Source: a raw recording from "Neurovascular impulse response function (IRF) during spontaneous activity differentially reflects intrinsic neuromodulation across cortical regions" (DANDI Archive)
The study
The authors use widefield imaging of dorsal cortex in awake, head-fixed mice to ask whether the coupling between spontaneous neuronal activity and haemodynamics depends on neuromodulation.

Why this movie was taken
It is one of many resting-state recordings, with no stimulus, and was not picked for its content. The female Thy1-jRGECO1a mouse has windows over both hemispheres, anterior up. Left: population neuronal calcium (jRGECO1a). Middle: acetylcholine (GRAB-ACh). Right: total haemoglobin, from reflectance; dilating vessels brighten. All show the same field as change from each pixel's clip median, so dark means below median; outside the exposed cortex is black. Contrast differs between panels. The 54 s excerpt has 181 frames, 0.3 s apart; acetylcholine and haemoglobin were sampled every 0.6 s, with alternate frames interpolated. Fluorescence was corrected for haemoglobin absorption, but vessel artefacts can remain. Smoothed; no motion or bleaching correction by the movie's makers; single cells not resolved; scale not recorded. Arousal measures: pupil about 21-26% of eye diameter until 44 s, then rising to 37%; whisking low, 0.03-0.09; body movement about 38-45 mV, then 46-51 mV from 46 s.

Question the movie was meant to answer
How do neuronal calcium, acetylcholine and blood volume vary across cortex during spontaneous activity, and how do they relate to each other and to arousal?

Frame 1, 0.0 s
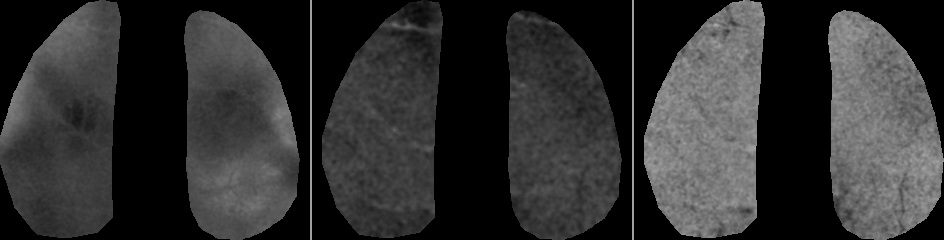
The dorsal cortex of an awake mouse is running on its own activity here, through three linked systems. Excitatory neurons, mainly pyramidal cells under Thy1, load with calcium when they fire, so jRGECO1a reports local population activity, including dendrites and axons in the upper layers. Basal forebrain cholinergic axons release acetylcholine across the sheet, which GRAB-ACh senses. Pial and penetrating arterioles set blood volume: in other work they dilate about a second after neurons become active, through neuronal, astrocytic and endothelial signals, while neuromodulators also act on vessels directly. The recording asks how far arousal-linked modulation alters that coupling.

At this moment the mouse is quiet, with a small pupil and little whisking. Its neurons are nonetheless unevenly active: calcium is higher over frontal cortex and along the lateral margins of both hemispheres, probably lateral somatosensory cortex, and lower in medial patches, perhaps limb sensorimotor cortex. This rough mirror symmetry fits callosal and shared thalamic drive, although posterior cortex, probably visual, is more active on the right. The left medial trough is deepest, crossed by paler lines that are probably vessels. Acetylcholine and haemoglobin are far more even, apart from vessel-like lines and slightly low acetylcholine over frontal cortex on both sides, so neither echoes the calcium map yet.

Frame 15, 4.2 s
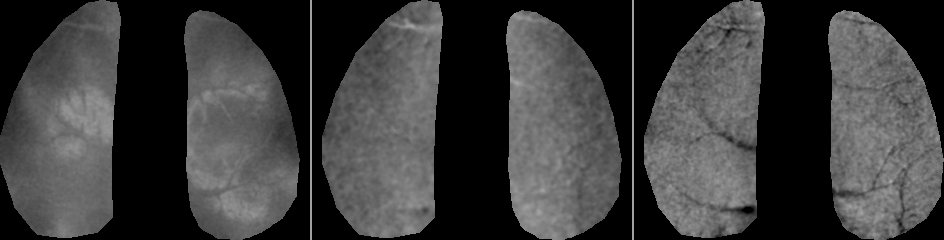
The cortical neurons switch between low and high population activity within about a second, as in the synchronised slow fluctuations of quiet wakefulness. Calcium sinks across both hemispheres at 1.5 s, then rebounds by 2.1 s. Posterior cortex, probably visual, leads a burst at 3.3-3.6 s, most strongly on the right, and is low again by 3.9 s. By 4.2 s the medial patches that began low, probably limb sensorimotor cortex, are high on both sides, along with posterior cortex. Recurrent excitation, callosal links and thalamic input probably recruit these areas together.

Blood volume moves more slowly and more uniformly: it climbs to a peak near 3.0 s, then falls by about 2 µM, and by 4.2 s the large surface vessels are below their median. It starts to rise while neurons are in their trough and falls as they recover, so shared vasomotion explains this swing better than a delayed response.

Acetylcholine dips with the calcium trough, then climbs broadly, consistent with diffuse cholinergic release despite a still-small pupil. It is slightly higher posteriorly at 3.6-4.2 s, where neurons have just fired, so it carries a faint trace of the calcium map. Its vessel lines flip from dark to bright, so they are probably residual haemodynamic artefact.

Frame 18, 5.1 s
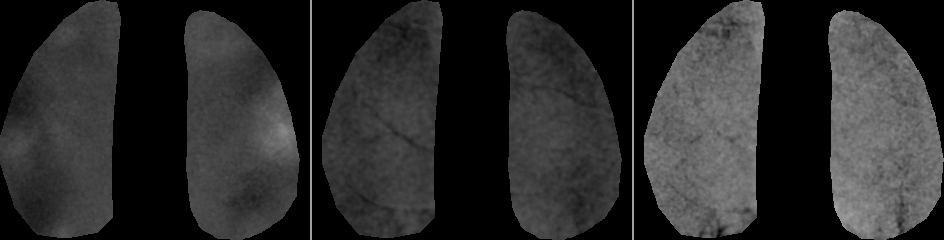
The high-activity episode in medial sensorimotor cortex ends, and the cortical populations shift to a lower state with activity remaining laterally. The medial patches stay high to 4.5 s, when left posterior cortex also rises. By 4.8 s the right patches have faded and the left ones have shrunk; by 5.1 s both sides are low while right lateral cortex, probably somatosensory, is active, with only a weak left counterpart. Falling recurrent or thalamic drive could end the episode; whether activity travels outward or separate networks take turns is unclear.

Blood volume stays about 1 µM below its median across the cortex, so no vascular response to the medial episode has arrived. Only the large surface vessels change, from darker than the tissue to slightly brighter by 4.8 s, perhaps too fast for arteriolar dilation, so pulsation or slight brain motion may contribute.

Acetylcholine drops everywhere by about 2% within 0.6 s, reversing its earlier climb as calcium falls. Haemoglobin is almost unchanged over that step, so residual absorption cannot explain the drop. A brief waning of cholinergic release along with cortical activity is plausible; stray jRGECO1a light, 3-9% of the sensor signal in a closely similar system (PMC11177117), is too small to produce it.

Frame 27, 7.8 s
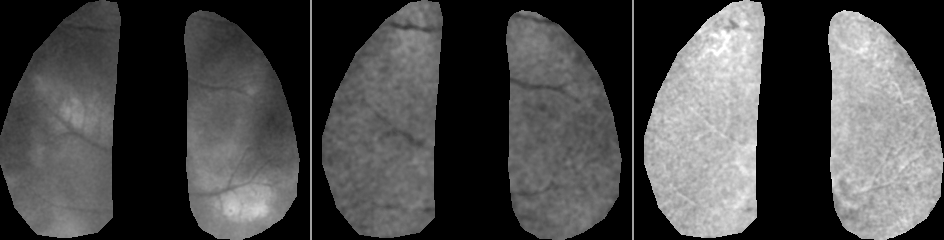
Cortical neurons pass through a widespread lull and then reactivate, while blood volume begins a slower, broader rise. By 5.4 s calcium has sunk across most of both hemispheres, deepest in right posterior cortex, probably visual. A second trough at 6.3 s is deepest posteriorly, while frontal-medial cortex and the left lateral margin stay relatively active. Right posterior cortex rebounds by 6.6 s, dims, and is strongly active at 7.8 s, together with weaker left posterior and medial cortex on both sides, probably limb sensorimotor. Synchronised recurrent and thalamic drive probably returns here.

Frontal vessel branches brighten by 6.9-7.2 s, most clearly on the left, and haemoglobin is high almost everywhere by 7.8 s. The frontal branches fill about a second after the relatively active frontal-medial patch at 6.3 s, so local neurovascular coupling may start the rise. Its rapid spread beyond frontal cortex suggests shared vasomotion or neuromodulation as well.

Acetylcholine falls until 7.2 s, then rises sharply alongside haemoglobin and calcium. Residual absorption should dim it, so a genuine cholinergic increase is plausible, although imperfect correction remains possible.

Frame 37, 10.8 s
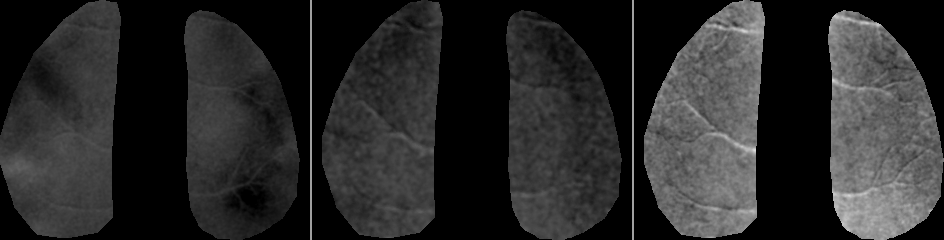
Cortical neurons fire their strongest burst so far and then sink into a shared low state, and blood volume follows. After a partial lull at 8.4 s, medial and posterior cortex reactivate on both sides by 8.7 s and stay high through 9.3 s, with right posterior cortex strongest, so recurrent or thalamic drive probably re-engages the same networks. By 9.9 s they have shut off, leaving right lateral cortex briefly active. By 10.8 s right posterior cortex, the strongest site of the burst, is among the least active, perhaps through withdrawn drive, inhibition or adaptation.

Haemoglobin stays high until 10.2 s and clearly drops by 10.8 s. Right posterior cortex fills more than the rest at 10.2 s, just over a second after its neurons peaked, and keeps its excess at 10.8 s, a regional match that fits neurovascular coupling. The large vessels reaching the midline, probably veins, stay bright while fine lateral branches darken, possibly arterioles narrowing upstream of slower-draining veins.

Acetylcholine rises broadly with the burst, highest in posterior cortex at 9.0 s, and falls from 9.6 s, before haemoglobin does. Simple residual absorption does not predict that order, so a rise and fall in cholinergic release is plausible.

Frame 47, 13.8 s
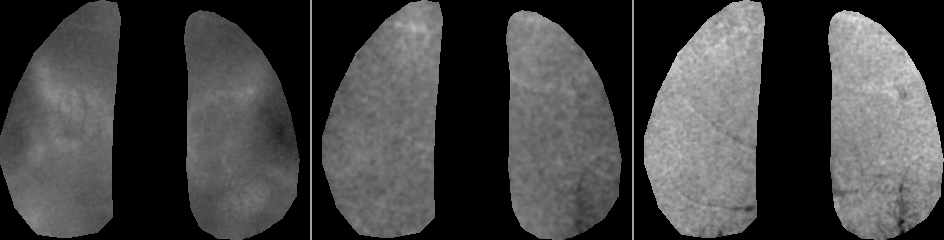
Cortical activity now alternates between lateral and medial populations, which looks more like separate networks taking turns than activity spreading outward. Both lateral cortices, probably somatosensory, are active at 11.4 s while right posterior cortex is low. After a brief medial flicker at 11.7 s, calcium sinks widely at 12.0-12.3 s, and lateral cortex re-engages at 12.9-13.2 s as medial areas stay low. By 13.8 s medial sensorimotor cortex has rebounded on both sides, posterior cortex has partly recovered, and right lateral cortex is low. Shifting thalamic or recurrent drive could produce this exchange.

Blood volume climbs from 11.4 s and plateaus at 12.0-12.6 s, when fine lateral branches that were dark at 10.8 s are bright, consistent with arteriolar dilation. The roughly one-second lag after lateral firing, and the weak rise in right posterior cortex where neurons were quiet, fit neurovascular coupling, but the cortex-wide spread suggests shared vasomotion too. Vessels then fade.

Acetylcholine bottoms near 11.4 s, recovers most in frontal cortex, dips at 13.2 s and rises broadly at 13.8 s with medial calcium. Haemoglobin is flat during this last rise, so changing absorption does not explain it, and cholinergic release becomes more plausible.

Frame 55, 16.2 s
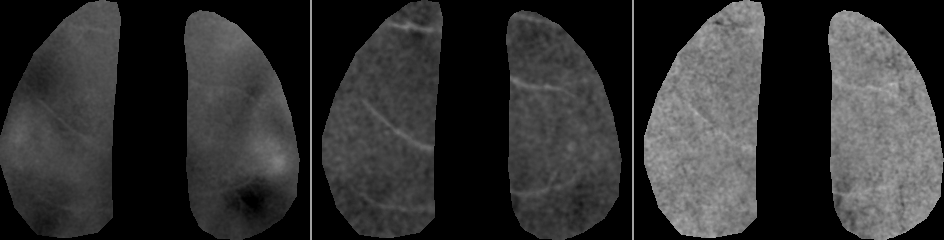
Cortical neurons swing between lateral and medial-posterior populations about once a second, as if networks take turns. The medial burst fades at 14.1 s, and posterior and medial cortex fire again at 14.4 s. By 15.0 s both lateral cortices, probably somatosensory, are active while posterior cortex is well below its median. At 15.3 s medial and posterior cortex fire on both sides, then by 15.9-16.2 s right lateral cortex takes over and right posterior cortex, probably visual, falls low. Such abrupt reversals probably reflect synchronised thalamocortical drive alternating with withdrawn drive or inhibition.

Blood volume makes one slow swing instead, rising to a cortex-wide peak near 15.0 s and falling by 16.2 s. The peak follows the 13.8-14.4 s activity by roughly a second, fitting neurovascular coupling, but its uniformity again suggests shared vasomotion.

Acetylcholine drops at 14.4 s while haemoglobin barely changes, rebounds at 15.0 s as blood volume peaks, then falls to below median at 16.2 s. The rebound and fall run with haemoglobin, opposite to residual absorption, so changing cholinergic release fits better, though overcorrection could mimic it. Surface vessels now stand out in this channel, probably as residual haemodynamic or motion artefact.

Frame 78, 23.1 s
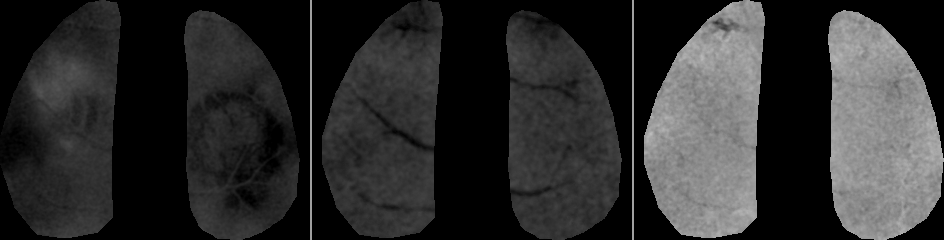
Cortical neurons keep swinging about once a second, but from 18.6 s they do so around a lower level. A burst at 16.5 s recruits medial and posterior cortex on both sides. Right posterior cortex, probably visual, is then low through 18.0 s while lateral cortex flickers, and recovers at 18.3 and 20.1 s, so it still tends to alternate with lateral cortex. Bilateral frontal-medial cortex is active at 19.8 s, but activity falls widely by 20.7 s. Both lateral cortices, probably somatosensory, fire strongly at 21.9-22.2 s, the left hardest, then fall low by 23.1 s, leaving a left frontal patch, perhaps motor, relatively active. Synchronised thalamocortical drive followed by its withdrawal could explain this.

Blood volume stays close to its median until 21.6 s, when fine branches start to darken, perhaps constricting arterioles. It is lowest at 22.2 s, about 1.5 s after the calcium collapse, and has returned toward median by 23.1 s, after the lateral burst, fitting lagged neurovascular coupling.

Acetylcholine sinks after 16.8 s and is lowest at 22.2 s. It falls with haemoglobin there, favouring reduced cholinergic release over absorption alone. Dark vessel lines in this channel are probably haemodynamic or motion artefact.

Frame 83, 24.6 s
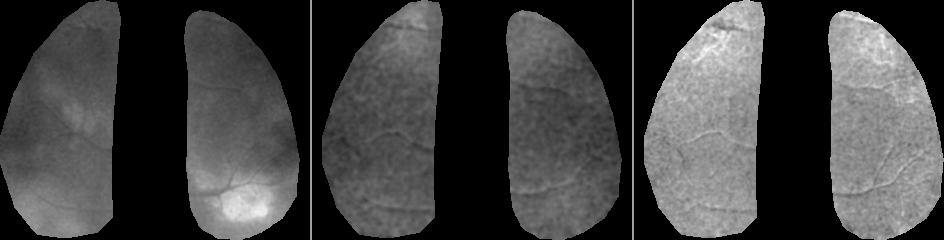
Right posterior cortex, probably visual, goes from low activity to an intense synchronous burst in about half a second. Its calcium is lowest at 24.0 s, recovers by 24.3 s and surges by 24.6 s, with weaker activity in left posterior and medial cortex. A thalamocortical volley or recurrent ignition after the lull could recruit these areas. Surface vessels look pale over the quiet patch and dark over the active one, as expected if blood carries no jRGECO1a and so changes less than the tissue.

Before this, left frontal activity becomes bilateral, and right anterior-lateral cortex fires at 23.4-23.7 s. Frontal vessel branches brighten from 23.4 s and pull further ahead of the rest by 24.6 s, a regional match that fits local neurovascular coupling. Posterior blood volume shows no matching surge yet, consistent with vascular delay.

Acetylcholine climbs gradually and at 24.6 s is highest frontally, with a second, weaker excess in posterior cortex where neurons are firing. Release is possible in both places, but its frontal overlap with haemoglobin could reflect overcorrection.

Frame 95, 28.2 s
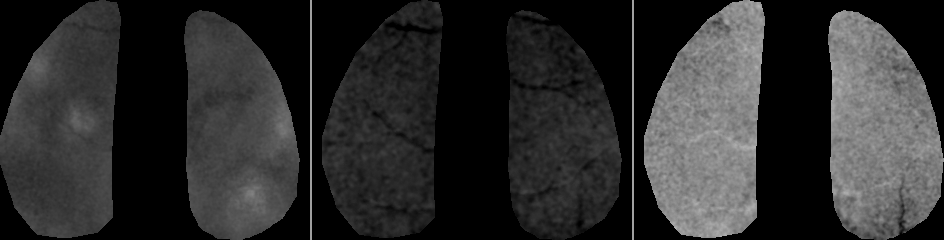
The posterior blood vessels now deliver the delayed response that was missing at 24.6 s. As the right posterior burst fades, the posterior branches fill with blood from 25.2 s and peak near 25.8 s, while the frontal ones fade. This lag of about a second, in the same region, is the clearest sign so far of local neurovascular coupling, probably arteriolar dilation. It is bilateral, matching the weaker left posterior activity. By 26.4 s large vessels reaching the midline brighten, perhaps as veins drain that blood.

Meanwhile the neurons keep switching networks: right lateral cortex fires at 25.2 s and medial areas at 25.8-26.1 s. Right posterior cortex is far below its median at 27.0-27.3 s, and a lateral-posterior vessel there darkens from 27.6 s, perhaps constricting, as small calcium patches return by 28.2 s.

Acetylcholine loses its frontal excess by 25.2 s while frontal blood volume stays high, but is highest posteriorly at 25.2-25.8 s, where blood volume peaks after the burst. Slow local release or overcorrection could each produce that focus. It then declines and drops cortex-wide by 27.6 s alongside haemoglobin, so cholinergic release probably wanes; haemoglobin's partial recovery at 28.2 s may exaggerate the low.

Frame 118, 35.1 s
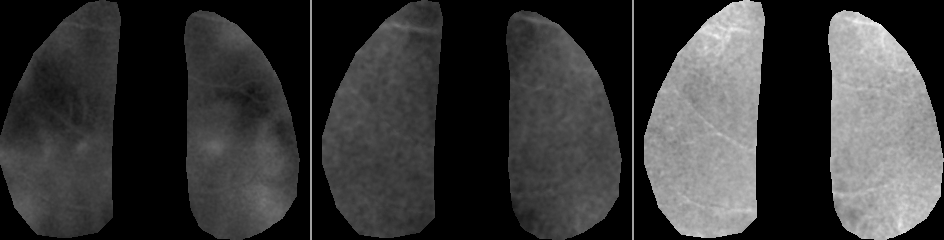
Frontal cortex now repeats the neurovascular sequence seen posteriorly. Frontal-lateral neurons, perhaps motor, fire on both sides at 32.4 s and more weakly at 33.0 and 33.9 s, while right lateral cortex behind them, probably somatosensory, stays deeply low from 32.7 s. Frontal blood volume pulls ahead of the rest by 34.2 s, and by 34.8-35.1 s the frontal vessels of both hemispheres are full and frontal calcium has faded. This lag of about 1-2 s in matching territory strengthens the case for local arteriolar dilation, within a cortex-wide rise.

The right posterior vessel that darkened at 28.2 s brightens with its branches by 30.6 s, after the calcium patch there has faded. Fine branches darken at 31.8 s, when right posterior and medial neurons fire again, so blood volume reflects recent activity rather than current firing.

Acetylcholine fluctuates, rising by 31.8 s, sinking to its lowest at 33.6 s, and recovering partly by 34.2-35.1 s. The first rise accompanies falling haemoglobin, so absorption could contribute; the later one accompanies rising haemoglobin and fits release better. Frontal acetylcholine exceeds the rest at 34.2 s but not at 34.8 s, when frontal blood volume is fullest, so simple overcorrection is unlikely.

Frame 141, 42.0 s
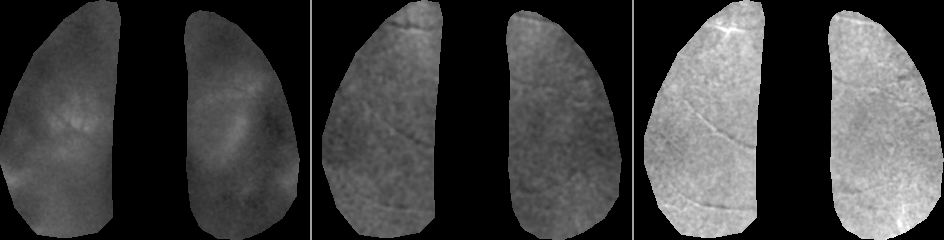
Cortical neurons produce one of the excerpt's strongest lateral bursts, then the populations that fired fall among the least active. Earlier, activity passes from right lateral cortex at 36.0 s to frontal-medial areas at 37.5 s. Both lateral cortices, probably somatosensory, light up at 39.0 s; the right surges at 39.3 s. By 39.6 s an active band lies further medially on both sides, and by 39.9 s medial cortex is active while the lateral patches are low, so here activity seems to sweep inward. Right lateral cortex bottoms near 40.5 s, suggesting withdrawn thalamocortical drive, inhibition or adaptation. Medial sensorimotor cortex fires on both sides at 41.7 s and is fading by 42.0 s.

Fine vessel branches are darkest at 39.6 s and refill from 40.2 s, first and most in both lateral cortices, about a second after they fired, fitting local coupling. The preceding darkening is cortex-wide, so shared vasomotion or neuromodulation probably contributes.

Acetylcholine falls with haemoglobin by 39.6 s, is low again at 40.8 s as haemoglobin recovers, then rises broadly by 42.0 s. Waning and renewed cholinergic release is plausible, while residual absorption could deepen the 40.8 s low.

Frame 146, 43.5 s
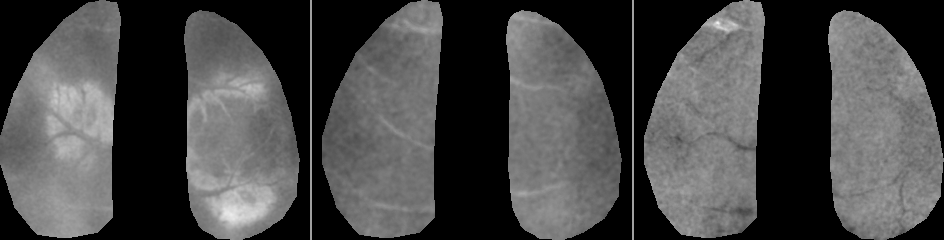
Neurons in left medial sensorimotor and right posterior cortex ignite together within about 0.3 s, the same pairing seen in earlier bursts and about as strong as the 9 s burst. The weak medial activity of 42.0 s fades by 42.6 s, and a small right posterior patch, probably visual, flickers on before the full burst at 43.5 s, which also recruits left posterior cortex, a right frontal-lateral strip and right midline cortex. Such abrupt, distant recruitment suggests a shared thalamocortical volley more than slow spread, perhaps seeded by that small patch.

Blood volume is high until 42.6 s, then drops across cortex, and fine branches and midline vessels darken by 43.5 s. The drop begins before the burst, so it cannot be its response; shared vasomotion, a lull or neuromodulatory constriction could cause it. The burst's own vascular response is still to come.

Acetylcholine climbs broadly between 42.6 and 43.5 s, mostly without the calcium hotspots, just before the pupil starts to dilate at 44 s. Cholinergic release with rising arousal is plausible, but falling haemoglobin could contribute.

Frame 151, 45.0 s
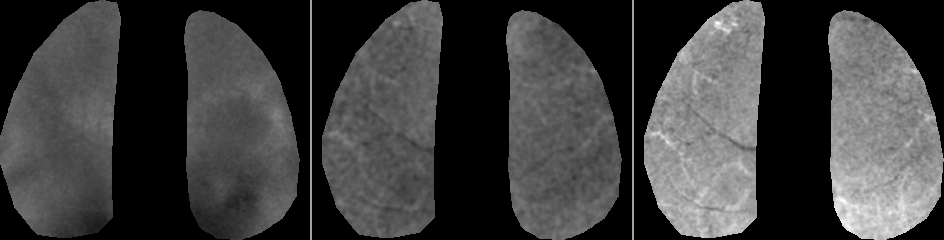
The strong medial-posterior burst collapses, and its vascular response arrives as neurons quieten. Calcium peaks at 43.8 s, then falls steeply between 44.1 and 44.4 s on the right, while left medial sensorimotor and left posterior cortex linger. Both lateral cortices, probably somatosensory, stand out at 44.7 s as right posterior cortex drops below its median; by 45.0 s most of the cortex has returned to near baseline. Withdrawn thalamocortical drive, inhibition or adaptation could explain the fall.

Blood volume bottoms at 43.8 s and then rises, most strongly in right posterior cortex, which is ahead of the rest by 44.4 s and fullest at 45.0 s, about 1-1.5 s after neurons there ignited. Left posterior cortex, where the burst was weaker, fills less. This fits local coupling, although lateral branches fill too, so shared dilation may contribute. Large midline-reaching vessels stay dark, probably veins not yet filled.

Acetylcholine peaks at 43.8 s with calcium, faintly echoing its map, then falls with it as haemoglobin rises and the pupil begins dilating. Brief cholinergic release tied to cortical activity is plausible; residual absorption could have exaggerated both changes.

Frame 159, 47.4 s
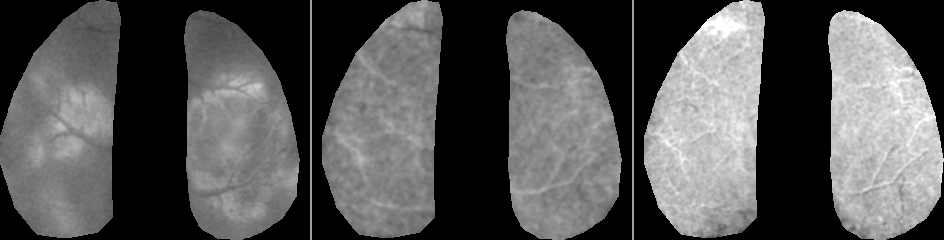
The mouse moves from quiet rest toward arousal, and its neurons settle into a more sustained bilateral pattern. After a brief right lateral flicker at 45.3 s, medial sensorimotor areas, perhaps limb cortex, and right posterior cortex fire at 45.9 s and fade by 46.2 s. As body movement increases, they re-engage and strengthen through 47.4 s, while frontal cortex rises least. Motor output, sensory feedback and arousal-linked thalamocortical drive could all contribute.

Blood volume is slightly low at 45.6-46.2 s, then rises almost everywhere, and right frontal-lateral branches turn bright, probably as arterioles dilate. The delay after the 45.9 s burst fits neurovascular coupling, but filling of the less active frontal cortex suggests arousal-related dilation as well. Paired dark and bright edges on the right posterior vessel suggest slight brain motion.

Acetylcholine also bottoms near 45.6-46.2 s, then rises broadly with haemoglobin and calcium. Residual absorption should oppose this, so arousal-linked release is likely, although bright vessel lines leave overcorrection or motion possible.

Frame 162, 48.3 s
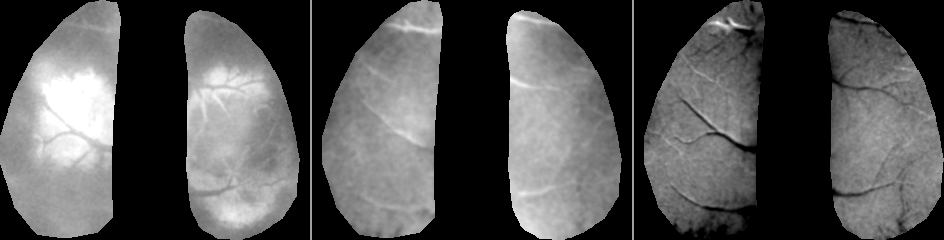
The mouse's growing arousal and movement now coincide with a cortex-wide surge that is strongest in the same sensorimotor and posterior networks. Left medial cortex, probably limb sensorimotor, surges at 47.7 s, eases at 48.0 s and is stronger and wider by 48.3 s. Right posterior cortex, probably visual, peaks at 47.7 s and stays active, while frontal cortex rises least. Movement feedback and arousal-linked thalamocortical drive could sustain this firing.

Blood volume drops instead, most in frontal and left posterior cortex, so the broad dilation of 47.4 s was not sustained. Large midline-reaching vessels, probably veins, darken from 47.7 s while fine lateral branches, perhaps arterioles, stay bright. In other mice large draining veins lose haemoglobin at the onset of locomotion before arteries fill, perhaps under raised intracranial pressure (PMC11931294), so venous compression is possible, as is noradrenergic constriction. Paired bright and dark vessel edges also become stronger than at any time during rest, so brain displacement contributes.

Acetylcholine rises broadly, slightly more in right central and right posterior cortex, beyond its resting range. Arousal-linked release is plausible, but its bright frontal and medial vessels mirror dark haemoglobin, so absorption or motion probably inflates it there.

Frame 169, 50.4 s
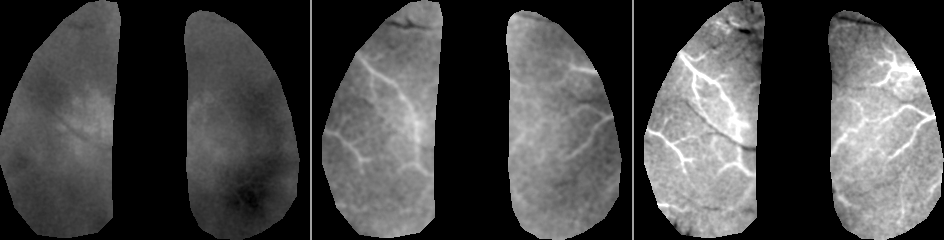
The long sensorimotor burst winds down, and the arterioles answer it with the excerpt's clearest dilation. Left medial neurons, probably limb sensorimotor, stay strongly active to 49.2 s, then the active patch dims and contracts toward the midline until little remains at 50.4 s. Right posterior cortex, probably visual, goes from active to well below its median, so drive is withdrawn or inhibition and adaptation take over even during raised arousal.

Blood volume is lowest at 48.6-49.2 s. Fine left medial branches fill by 48.9-49.2 s, within about 1.5 s of the surge, fitting neurovascular coupling. By 49.8-50.4 s arterial trees entering from the lateral margins are full on both sides, including beyond the most active patches, so upstream or arousal-related dilation probably contributes. Frontal cortex stays below its median. Midline-reaching vessels stay dark until 50.1 s and fade toward baseline as their paired edges weaken, so relaxing brain displacement, or veins refilling, could explain it.

Acetylcholine plateaus at 48.6-49.2 s and falls with calcium as haemoglobin rises, so absorption may contribute alongside waning release. Its vessels now copy the bright arterial tree, pointing to overcorrection there.

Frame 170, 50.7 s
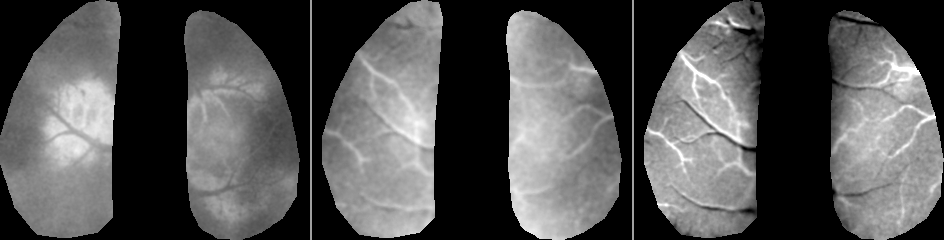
Left medial neurons, probably limb sensorimotor, fire again almost at once after winding down, joined within one 0.3 s frame by a right frontal-lateral strip, right midline cortex and right posterior cortex, which was well below its median at 50.4 s. This repeats the 43.5 s combination, so a shared thalamocortical volley remains likelier than spread, and the posterior lull was brief. The left patch fires hardest while lateral cortex stays lower; blood, lacking jRGECO1a, leaves dark branches across the active tissue.

The lateral arterial trees are still full, which reflects the earlier firing, as this burst is too recent to have dilated them. Midline-reaching veins darken again on both sides with paired bright and dark edges, so renewed brain displacement fits best, with movement-related compression possible.

Acetylcholine rises broadly, most near the midline, consistent with arousal-linked release. Its signal is bright over both full arteries and dark veins, so neither overcorrection nor residual absorption alone explains the vessel artefacts.

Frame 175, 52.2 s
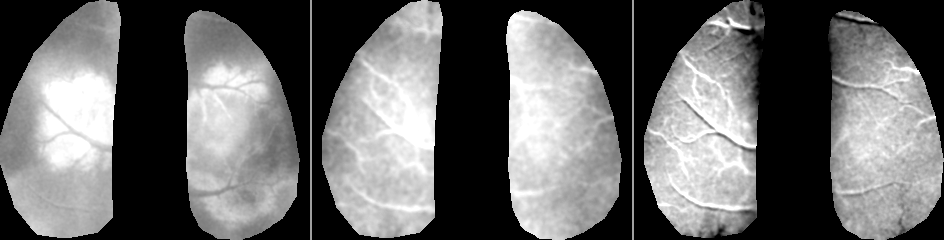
The left medial neurons, probably limb sensorimotor cortex, sustain their firing instead of shutting off, then surge to one of the excerpt's strongest bursts. Their patch dims slightly at 51.3 s, recovers by 51.9 s and jumps by 52.2 s together with the right frontal-lateral, midline and posterior populations. Continued movement feedback and arousal-linked thalamocortical drive probably hold these networks active, while lateral and frontal cortex stay lower.

Blood volume dips at 51.0 s, then builds in medial cortex on both sides; fine left medial branches fill by 52.2 s, about 1.5 s after the 50.7 s burst, fitting lagged neurovascular coupling. The right lateral arterial trees fade and frontal cortex stays below its median, so dilation is not uniform. The large midline-reaching veins carry parallel bright and dark edges, favouring slight brain displacement over compression for their darkening.

Acetylcholine is far above its resting range at 51.0 s and keeps rising to 52.2 s, especially in medial cortex of both hemispheres. Arousal-linked release is likely. The medial focus overlaps rising haemoglobin and intense calcium, so overcorrection and a little stray jRGECO1a light could add to it, but calcium leakage of a few per cent could not supply the broad rise.

